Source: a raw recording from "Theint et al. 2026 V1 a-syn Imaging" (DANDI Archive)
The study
Lewy body dementias involve alpha-synuclein aggregates in cortical neurons and impaired visual perception. The authors injected primary visual cortex (V1) of Thy1-jRGECO1a mice with alpha-synuclein pre-formed fibrils, which seed aggregates, or a control solution, and imaged the awake mice through a cranial window over the following months.

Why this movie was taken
It is one of many recordings of spontaneous and visually evoked activity. Here the head-fixed mouse faces a black screen, 2 months after injection; the file does not say which injection. Two-photon imaging, upper layers of V1. jRGECO1a is a red calcium indicator that brightens in neurons and their processes when they fire; it does not report aggregates. Left: fluorescence. Right: rise above each pixel's 30th percentile in this clip (black 0%, white +89%), smoothed; faint flickering grain is photon noise. Raw rate 10 Hz, 4 frames averaged, so 0.4 s per frame; 150 frames, 0 to 59.6 s, excerpted from a longer recording. Pixels 1.1 µm. Frames were rigidly aligned; motion in depth remains and bleaching is uncorrected. Brief events are blurred by averaging. Orientation may be rotated or mirrored.

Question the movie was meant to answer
Which cells are active without a visual stimulus, when, how often, and how are their signals related in time?

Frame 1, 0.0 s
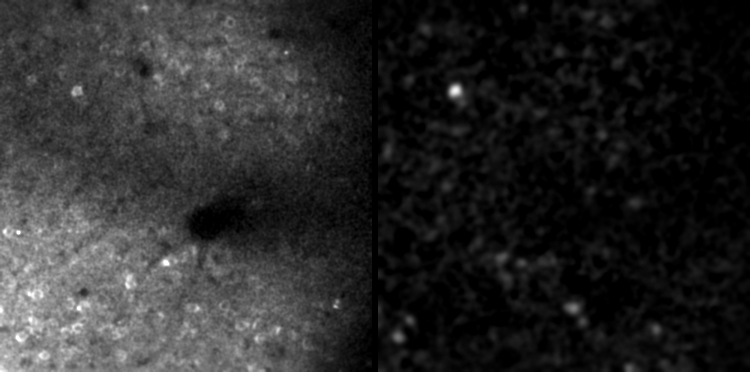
This is a patch of upper-layer primary visual cortex in an awake mouse, where neurons expressing jRGECO1a, mostly excitatory pyramidal cells in Thy1 lines, sit in a mesh of dendrites and axons. Spikes open voltage-gated calcium channels, calcium binds the indicator, and the soma brightens within tens to hundreds of milliseconds, then fades more slowly as calcium is pumped out. Many somata appear as rings because the indicator fills the cytoplasm but is largely excluded from the nucleus; the diffuse glow between them is neuropil. Blood absorbs light and carries no indicator, so the dark body and its broad band are probably a vessel and its shadow, where activity would be under-detected. A few compact bright spots may be indicator in lysosomes, common with red sensors, rather than firing.

With a black screen, firing should reflect recurrent input, thalamic drive and arousal, so the recording asks which cells fire and whether they fire together.

Right now the network is mostly quiet. One ring-shaped soma, well away from the vessel, stands far above its own baseline, so it has probably just fired a burst. A few cells across the vessel are weakly raised, while neuropil shows no broad rise, arguing against a population-wide event. One frame cannot say whether these signals are rising or decaying.

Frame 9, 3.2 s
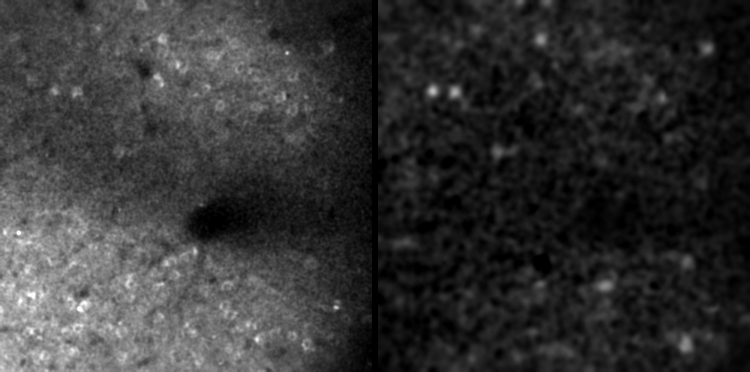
The network goes from sparse, scattered firing to more shared activation. The ring-shaped soma from the first frame was already falling: its signal roughly halves by 0.4 s and is gone by 1.2 s, as expected when a burst ends and calcium is cleared. Through 2.0 s only a few other cells take turns, over very quiet neuropil. At 2.4 s that soma fires again while the neuropil is still near baseline, and a neighbour about 25 µm away rises with it to about half its height. By 2.8 s cells on both sides of the vessel have joined and neuropil is modestly raised across the field. The first soma then declines to 3.2 s, while the neighbour dips and climbs again. Their onsets share one 0.4 s frame and their courses then diverge, so shared input with different spike timing is likelier than one cell driving the other.

A brief rise in arousal could probably recruit cells and neuropil together. However, a persistently bright body beside the vessel vanishes by 2.8 s, falling below its baseline, so a depth shift, perhaps from the mouse moving, may have contributed to the broad rise.

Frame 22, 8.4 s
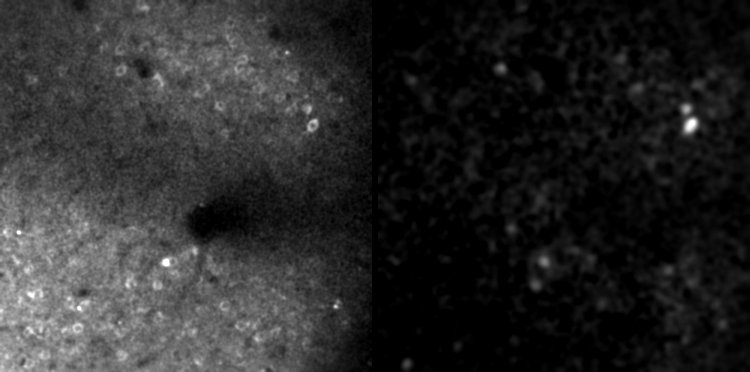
The network stays modestly active, with firing passing between small groups of neurons, and quiets only at the end. The neuropil remains raised by roughly 5 to 15% on both sides of the vessel until 8.0 s and drops towards baseline at 8.4 s. The neighbour in the earlier pair peaks at 3.6 s and is quiet by 4.8 s, while a cell across the field climbs from 4.0 to 4.8 s and has largely faded by 5.6 s.

Two somata about 17 µm apart fire strongly together at 6.4 to 6.8 s, are nearly quiet from 7.2 to 8.0 s and fire again at 8.4 s, the larger ring strongest. Paired bursts under shared input fit best. The bright body beside the vessel does fluctuate, but it is dimmer at 6.4 s, when the pair is near its peak, than at 7.6 to 8.0 s, when the pair is quiet. Movement in depth therefore explains the gap poorly. Nor is it needed for the fast loss: in the visual cortex of Thy1-jRGECO1a mice the signal halves in about 0.11 to 0.18 s after a response [PMC6181368], so a burst can fade within a frame or two.

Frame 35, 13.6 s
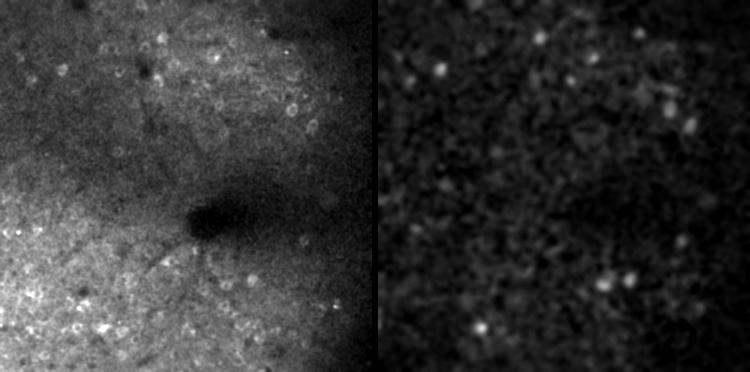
Cortical firing passes from one small group of neurons to another, then the field becomes more broadly active. The earlier pair fades gradually through 8.8 s and is quiet by 9.6 s, while the bright body beside the vessel is in view. Their calcium therefore probably did fall after a real burst, rather than the cells simply leaving focus.

On the bright body's side, three somata are raised at 9.2 s; the strongest weakens by 10.0 s, is strong again at 10.4 s and fades by 10.8 s, like two bursts. At 11.6 s two cells at opposite field borders flash over quiet neuropil. Two neighbours about 28 µm apart then begin to rise at 12.4 s and are both strong at 12.8 s, suggesting near-coincident bursts, probably from shared input. They diverge at once: one stays strong at 13.2 s as the other nearly fades, and both are moderately raised at 13.6 s.

By 13.6 s cells on both sides of the vessel and the neuropil are modestly raised, and the larger ring of the earlier pair is active again. Arousal could do this, but the bright body has dropped below baseline, so depth movement may contribute. The field-wide dip at 10.8 to 11.2 s, when that body was brightest, fits the same explanation.

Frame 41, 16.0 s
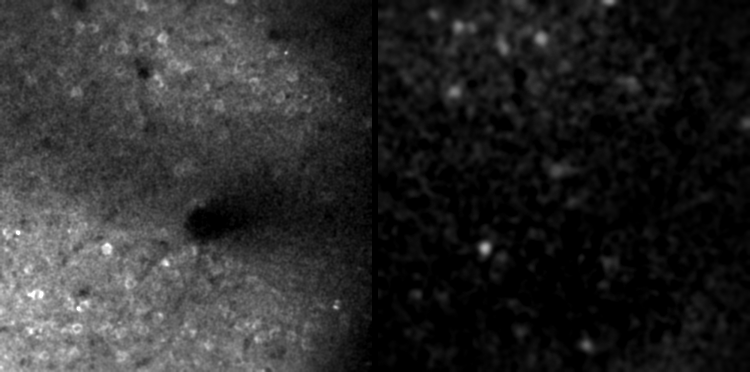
The shared activation holds from about 14.0 to 14.8 s and then ebbs, leaving one neuron in prolonged firing. The neuropil is highest at 14.0 s on the bright body's side and at 14.8 s across the vessel. At 14.0 s a small cluster of somata near the vessel is raised, including the two neighbours that burst together at 12.8 s. The pair is still raised at 14.4 s and gone by 15.2 s, as calcium clears.

A separate soma on the same side of the vessel appears at 14.0 s, dips at 14.4 s, is brightest around 14.8 to 15.6 s and is still raised at 16.0 s. Earlier bursts cleared in about a second, so it probably kept receiving input and spiking. It stays bright while the neuropil on its side falls to baseline, so its signal is not just the field-wide change. Across the vessel, another cell peaks at 14.8 s and has largely faded by 15.6 s.

The bright body stays close to its own baseline throughout, including at 16.0 s when the neuropil has fallen. Movement in depth therefore explains the end of this rise poorly; weakening shared input or arousal is more likely.

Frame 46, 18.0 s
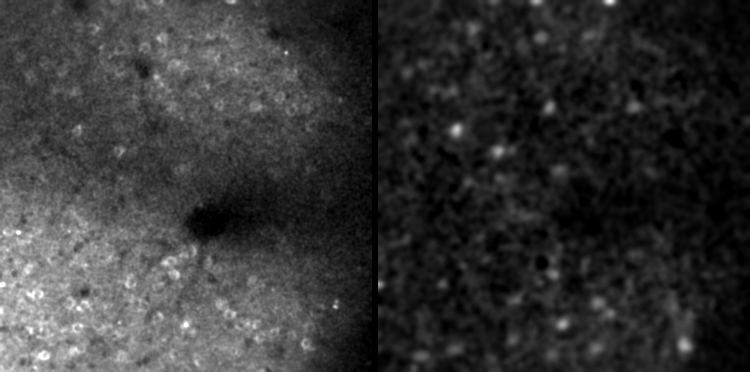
Three neighbouring neurons fire together in this interval, a clear coordinated event, before the whole field brightens again. The soma in prolonged firing is still raised at 16.0 s but nearly gone by 16.4 s. In Thy1-jRGECO1a mice the signal halves in under 0.2 s [PMC6181368], so the end of spiking could explain this, although the bright body beside the vessel brightens at the same time and a small focal change may add. Two somata across the vessel strengthen to 16.4 s and mostly fade as the field reaches its lowest level at 16.8 s.

At 17.2 s three ring-shaped somata within about 50 µm light up together, with another across the vessel and two at the far border. The bright body is still clearly visible and neuropil is only faintly raised, so shared input probably made these cells burst. The trio then diverges: one remains strong at 17.6 s while the other two largely fade, suggesting different spike numbers.

By 18.0 s other somata on both sides and the neuropil are raised, and the bright body is slightly below baseline, so depth movement may contribute again.

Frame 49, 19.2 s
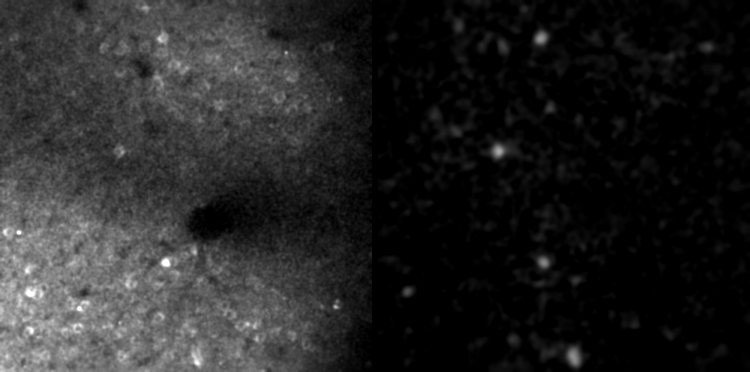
Firing narrows from a broad activation to a few neurons that stay active while the network around them quiets. The neuropil is still raised at 18.4 s, eases by 18.8 s and is at or below baseline by 19.2 s. Several somata come and go: one across the vessel is bright at 18.0 and 18.4 s, weak at 18.8 s and gone by 19.2 s, while another near the vessel peaks at 18.4 s and fades within 0.4 to 0.8 s.

One ring-shaped soma stays raised from 18.0 to 19.2 s, so it probably keeps spiking. A neighbour about 14 µm away joins it only at 18.8 s, so the two overlap briefly rather than share a time course. A soma far across the vessel appears at 18.4 s, peaks at 18.8 s and is declining by 19.2 s.

The bright body beside the vessel recovers from below baseline to clearly raised as the neuropil falls. This repeated opposition favours movement in depth, so its signal is weak evidence of firing.

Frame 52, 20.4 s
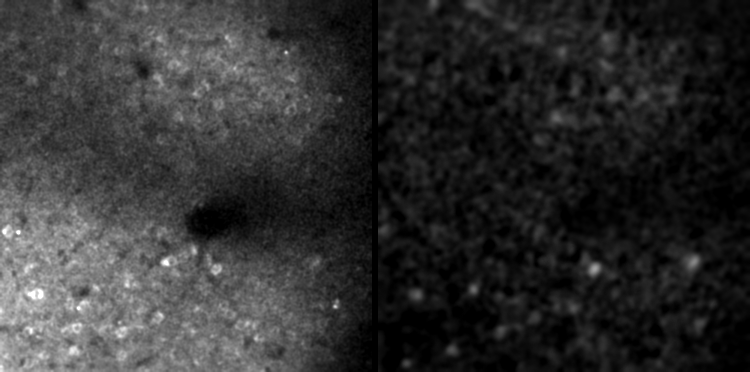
The few neurons that outlasted the broad activation drop out, and a different set becomes active as the field-wide signal returns. Two somata across the vessel that were strongly raised at 19.2 s are almost gone by 19.6 s, while neuropil reaches its lowest level and the bright body peaks. The signal in Thy1-jRGECO1a mice halves in under 0.2 s [PMC6181368], so the end of spiking can explain this loss; movement in depth may add to it.

One soma beyond the vessel's dark end climbs over about 0.8 s, from just above baseline at 19.6 s to clearly bright by 20.4 s, which could be accumulating spikes. Two somata on the bright body's side are raised together at 20.0 s and only slightly weaker at 20.4 s, as another cell close to the vessel lights up.

Neuropil climbs from 20.0 to 20.4 s, while the bright body dims without falling below its baseline. Arousal could contribute, but the same opposition leaves depth movement possible.

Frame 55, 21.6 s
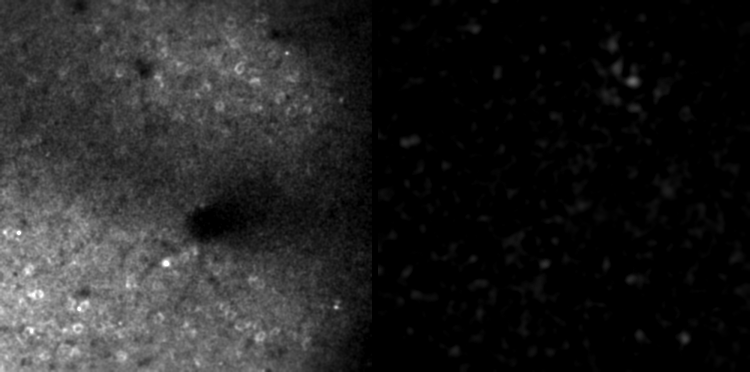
One neuron produces one of the stronger soma responses so far, while the field around it flickers up and down. This cell, across the vessel from the bright body, is faintly raised at 20.8 s, saturates the display scale at 21.2 s and is only weakly raised by 21.6 s. A short burst, with spikes adding calcium faster than it is cleared, would explain this. The surrounding tissue rises far less, so the peak is not just field-wide change. Its steep fall coincides with the field dropping to near or below baseline, but it is no faster than calcium clearance allows.

A soma about 260 µm away and another on the bright body's side also peak at 21.2 s, too little to establish coupling. Another cell at the edge of the vessel's shadow flashes at 20.8 s and mostly fades by 21.2 s.

The soma that had climbed to 20.4 s is nearly gone by 20.8 s as the bright body recovers, so it was at most a brief burst and could partly reflect focus. At 21.6 s, however, the body is only modestly raised despite the low neuropil, so their opposition is not strict.

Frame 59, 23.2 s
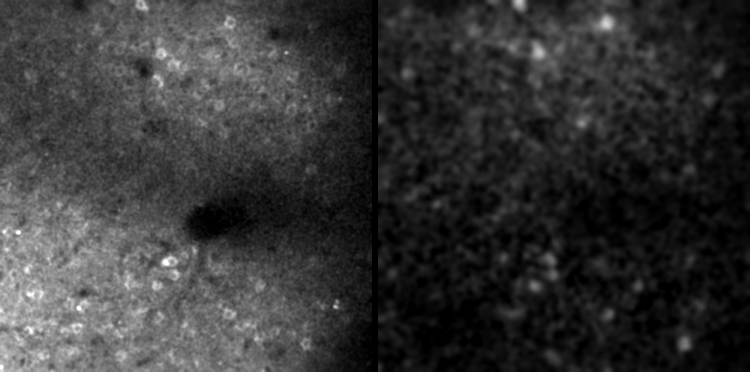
The network becomes active again, with recruitment strongest across the vessel from the bright body. At 22.0 s scattered somata join a modest neuropil rise; one near-side ring peaks at 22.4 s and is gone by 22.8 s, like a brief burst. Neuropil across the vessel stays faintly raised at 22.8 s while the near side sits around or below baseline, then strengthens at 23.2 s with several bright somata. One of these was already raised at 22.8 s, so they did not all start together. Local recurrent input could favour one side, but tilting tissue could too.

A soma just beside the bright body stays raised from 22.0 to 23.2 s through the field's fall and recovery, better evidence of sustained spiking. Two more rings join beside the body at 23.2 s, while the body itself is only slightly dimmer than at 22.8 s and still above baseline. A large focal change is therefore unlikely, and the strong one-sided recruitment at 23.2 s is probably mostly real. A far near-side soma vanishes at 22.4 s and returns at 23.2 s, tracking the field, so it need not have fired twice.

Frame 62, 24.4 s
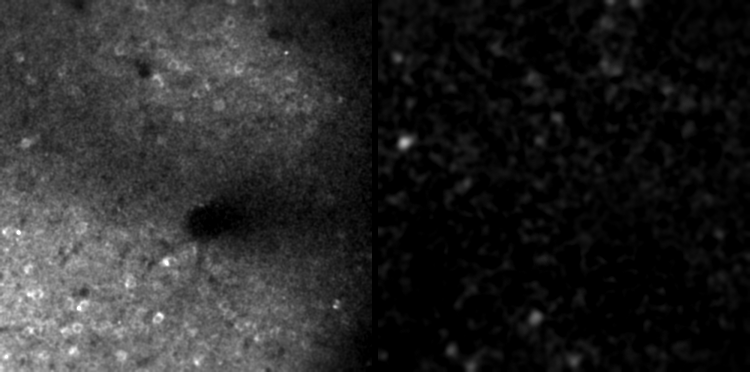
The network keeps recruiting different neurons during a neuropil rise that is strongest across the vessel, then falls nearly silent at 24.4 s. A far-edge ring active at 23.2 s is strongest at 23.6 s and fades over the next 0.8 s. Two near-side somata about 100 µm apart rise at 23.6 s and are both strong at 24.0 s. One is still clearly raised at 24.4 s and the other only faintly, so overlapping bursts from shared input are plausible, with different spike counts or clearance.

A soma at the edge of the field, along the vessel band, rises sharply at 24.0 s and stays bright as its surroundings fall to baseline, the best evidence here of a real calcium transient. A cell across the vessel flashes at 24.0 s with a weaker neighbour, and both are nearly gone 0.4 s later, as short bursts can be with this fast indicator.

The bright body is below baseline at 23.6 and 24.0 s and recovers as neuropil drops, so depth movement may contribute. However, the far near-side soma that had tracked the field fades at 24.0 s while neuropil remains raised, so it partly follows its own course.

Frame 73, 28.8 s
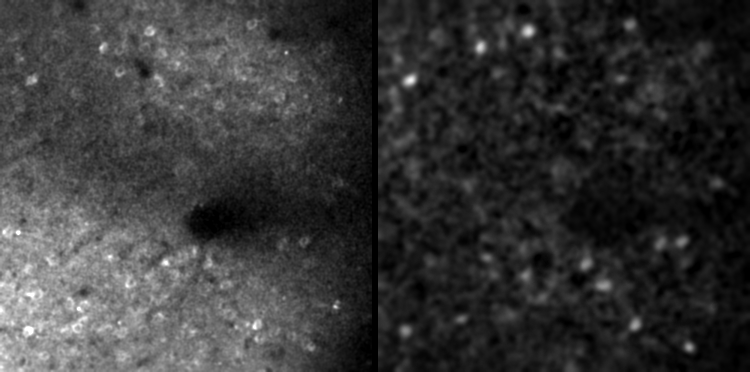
The network moves through near silence, a brief recruitment, silence again, then its widest co-activation of this interval. The edge soma bright at 24.4 s is weak by 24.8 s and gone by 25.2 s, compatible with a real transient clearing. Two near-side neighbours are raised at 25.2 s, weak at 26.0 s and raised again at 26.4 s, so they may share input, but part of this follows the field.

At 27.2 s one soma across the vessel, another at the field's far edge and a near-side ring are all strong over modest neuropil. Two fade at once while the far-edge soma stays strong at 27.6 s, and all three are lost by 28.0 s. By 28.8 s a different set is active: three strong somata across the vessel, one of which began at 28.4 s, and several weaker cells on the near side, including an adjacent pair. Shared drive, perhaps arousal, could recruit them. The bright body dims back to its baseline as neuropil rises, so depth movement may contribute. That opposition is loose: body and near-side neuropil rise together at 26.4 s, and neither is raised at 28.0 s.

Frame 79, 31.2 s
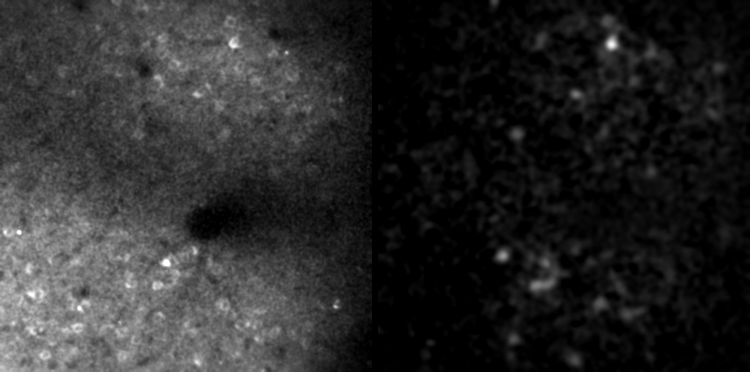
The shared activation at 28.8 s continues to build before the field empties, and two neurons fire strongly along the way. One soma across the vessel climbs from 28.8 s, saturates the display at 29.2 and 29.6 s, then declines in steps through 30.0 and 30.4 s; the other two of that trio are weak by 29.2 s. The decline begins while the bright body stays dim and nothing suggests refocusing, so it probably reports calcium clearance after a burst.

On the near side, one of two adjacent rings, about 14 µm apart, is raised from 29.2 to 30.0 s; its neighbour then surges at 30.4 s, weakens at 30.8 s and is faint at 31.2 s. That graded decline is what calcium clearance should look like. The first ring is still weakly raised as its neighbour fires, so their activity overlaps, with separate spike timing rather than synchrony.

Neuropil peaks near 29.6 s with the bright body below baseline, and falls towards baseline at 31.2 s as the body returns, so depth movement may contribute. A soma across the vessel nonetheless brightens from 30.8 to 31.2 s against that fall, favouring real firing.

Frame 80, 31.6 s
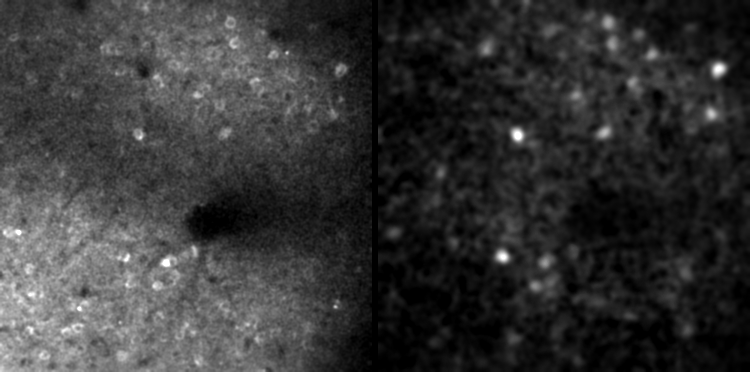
The network is recruited again within 0.4 s, mainly across the vessel from the bright body. One soma there, already weakly raised at 31.2 s, now saturates the display, as expected if added spikes bring in calcium faster than it is cleared. Two somata near the field's far edge and another close to the vessel shadow brighten with it, while several neighbours rise weakly. On the near side, one already active ring strengthens to near saturation, but much of the surrounding neuropil rises only a little.

The soma that brightened against the field's fall at 31.2 s now declines while the neuropil around it rises. Its course runs opposite to the field both times, which strengthens the case for a real transient that is now clearing.

Shared recurrent input, perhaps with arousal, could recruit these cells together. The bright body is at its brightest so far as the neuropil rises, the reverse of its usual opposition. Movement in depth therefore explains this event poorly, and it is good evidence of real co-activation, although slight tilt could still sharpen some rings.

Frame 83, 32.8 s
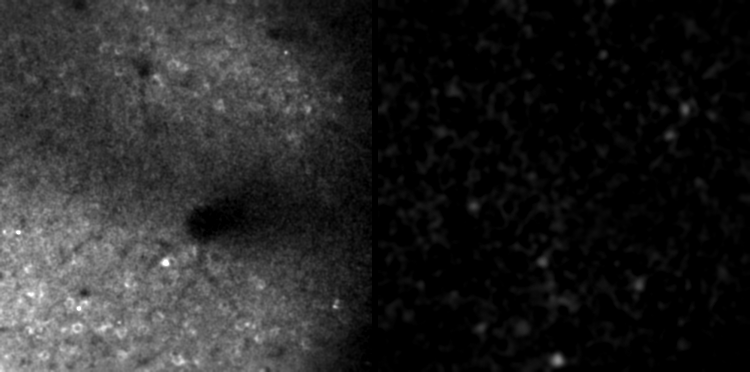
The broad recruitment collapses within 0.4 s, leaving a short sequence of local responses before the network becomes almost silent at 32.8 s. By 32.0 s the strongest somata across the vessel and the active near-side ring have fallen to roughly 40% of their peaks. The bright body is dimmer but still above its baseline, and with this fast indicator such a drop is what calcium clearance after a shared brief burst should give.

Near the field's far edge, one soma stays strong at 32.0 s, is faint at 32.4 s and is gone by 32.8 s. A neighbour about 28 µm away appears at 32.0 s, peaks at 32.4 s and declines. These staggered courses suggest separate spike timing rather than one synchronous burst. Two adjacent somata elsewhere across the vessel flare only at 32.4 s.

The bright body dips to about baseline at 32.4 s as near-side neuropil rises, then returns at the field's low, so the opposition missing at 31.6 s is back. A soma at the near-side field edge stays raised from 32.4 to 32.8 s despite that drop, the better evidence of continuing calcium elevation.

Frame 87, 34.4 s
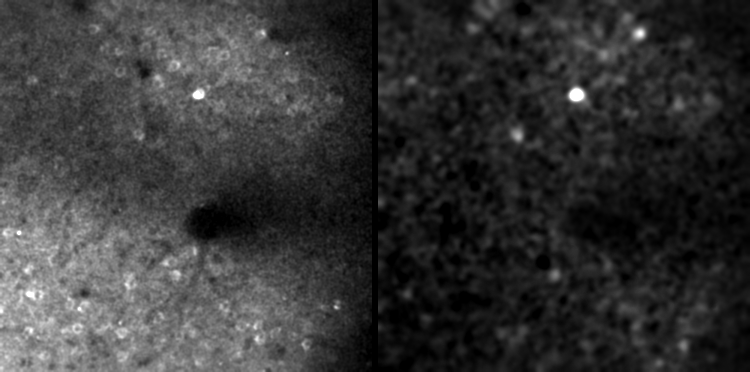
The cortex stays nearly silent until about 33.6 s; one neuron across the vessel then fires strongly and others join. That soma is near baseline at 33.6 s, clearly raised at 34.0 s and saturates the display at 34.4 s, becoming one of the brightest structures in the field. It brightens well before and far beyond the surrounding neuropil, so probably a spike burst loaded it with calcium. A soma about 80 µm away follows a weaker version of the same two-step rise, and a third, near the field's far edge, is strong only at 34.4 s. Shared input is plausible, with different spike numbers or onset times.

On the near side, the edge soma from 32.8 s is only faint by 33.2 s, compatible with calcium clearance, while another there flares briefly.

Neuropil rises on both sides at 34.4 s, perhaps with arousal. The bright body had already reached its low point at 34.0 s, while the neuropil was still near baseline, and it does not change further at 34.4 s. A focal shift may accompany this event, but it does not by itself explain the broad rise.

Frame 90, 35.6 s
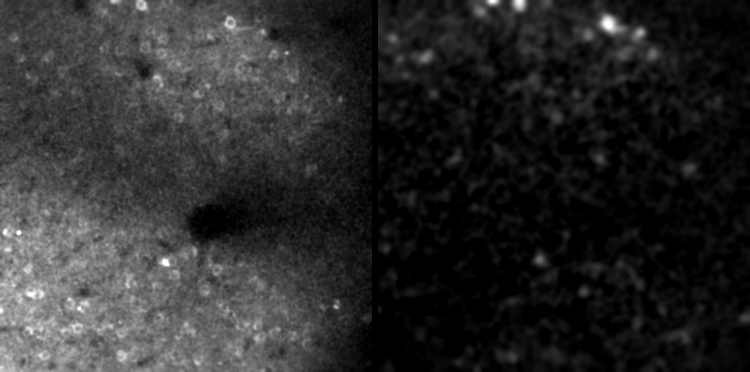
Strong firing passes from one neuron to a local group at the field's far edge while the rest of the network quiets. The saturated soma dims at 34.8 s and is much weaker by 35.2 s. Its first drop comes while neuropil is still slightly rising, so calcium clearance after a burst is the likelier reading. The soma about 80 µm away has already faded at 34.8 s, so the two shared an onset but not a decay.

Three near-side rings flare at 34.8 s; one is lost by 35.2 s and the other two by 35.6 s.

The far-edge soma stays strong through 35.2 s, probably with repeated spiking, and is weaker by 35.6 s as a crisp ring about 37 µm away lights up. Two close somata at the field border become strong in the same frame. Shared local input could recruit them, but the bright body returns as neuropil falls nearly everywhere except that edge, so depth movement or tilt may have helped reveal this group.

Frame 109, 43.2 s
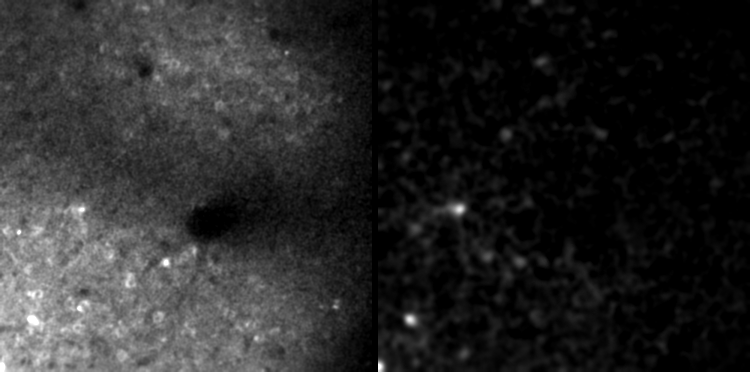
The network turns over between sets of active neurons, then falls almost silent before a few near-side cells light up. The crisp far-edge ring and one of the field-border somata are still raised at 36.8 s, as is neuropil on both sides. One soma across the vessel saturates at 37.6 s and is joined by two on the near side at 38.0 s; all three drop steeply at 38.4 s with the field. A different soma across the vessel saturates at 38.8 s over nearly silent neuropil, strong evidence of its own burst. By 39.2 s two more saturate, one about 90 µm from it and one on the near side, and all three have faded by 40.0 s. The staggered onsets suggest separate bursts, perhaps under shared drive, not one synchronous volley.

At 38.4 s the bright body and the neuropil are both at a low point, unlike their usual opposition, so a brief depth excursion may have cut the field's signal. A near-side ring fires at 40.4 s and is fading at 40.8 s over quiet neuropil, favouring real firing.

At 41.6 to 42.0 s almost nothing is raised. Two near-side bodies and one in the field corner then brighten in step to 43.2 s, as many rings across the vessel blur, so a focal shift has probably revealed them.

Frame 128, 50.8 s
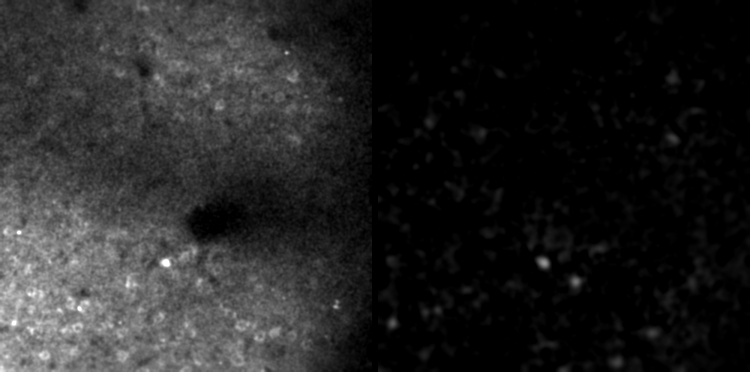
Several neurons fire together at 43.6 to 44.0 s, the strongest coordinated event in this interval, before sparse firing resumes around one unusually persistent signal. Two near-side neighbours about 30 µm apart, the same pair that burst together at 12.8 s, saturate at 44.0 s with a soma beside the bright body and another some 260 µm away across the vessel. All fall steeply by 44.4 s. The bright body stays clearly in view and neuropil rises only modestly, so shared input probably drove this; the pair rises together again, more weakly, at 45.2 s.

The compact near-side body that appeared by 43.2 s, with faint processes, stays raised with fluctuations through 48.4 s and fades to nothing by 50.8 s. One burst clears far sooner, so repeated spiking is possible. However, the focal plane now looks lastingly different from that before 42 s, so its brightness may partly mean it came into view.

A soma across the vessel saturates at 45.6 s, halves by 46.0 s and fades by 47.2 s, like a strong burst. At 48.4 s a compact body about 9 µm from the second one seen at 43.2 s saturates against the silent field, probably a neighbouring cell's burst. One near-side soma fires alone at 49.2 s.

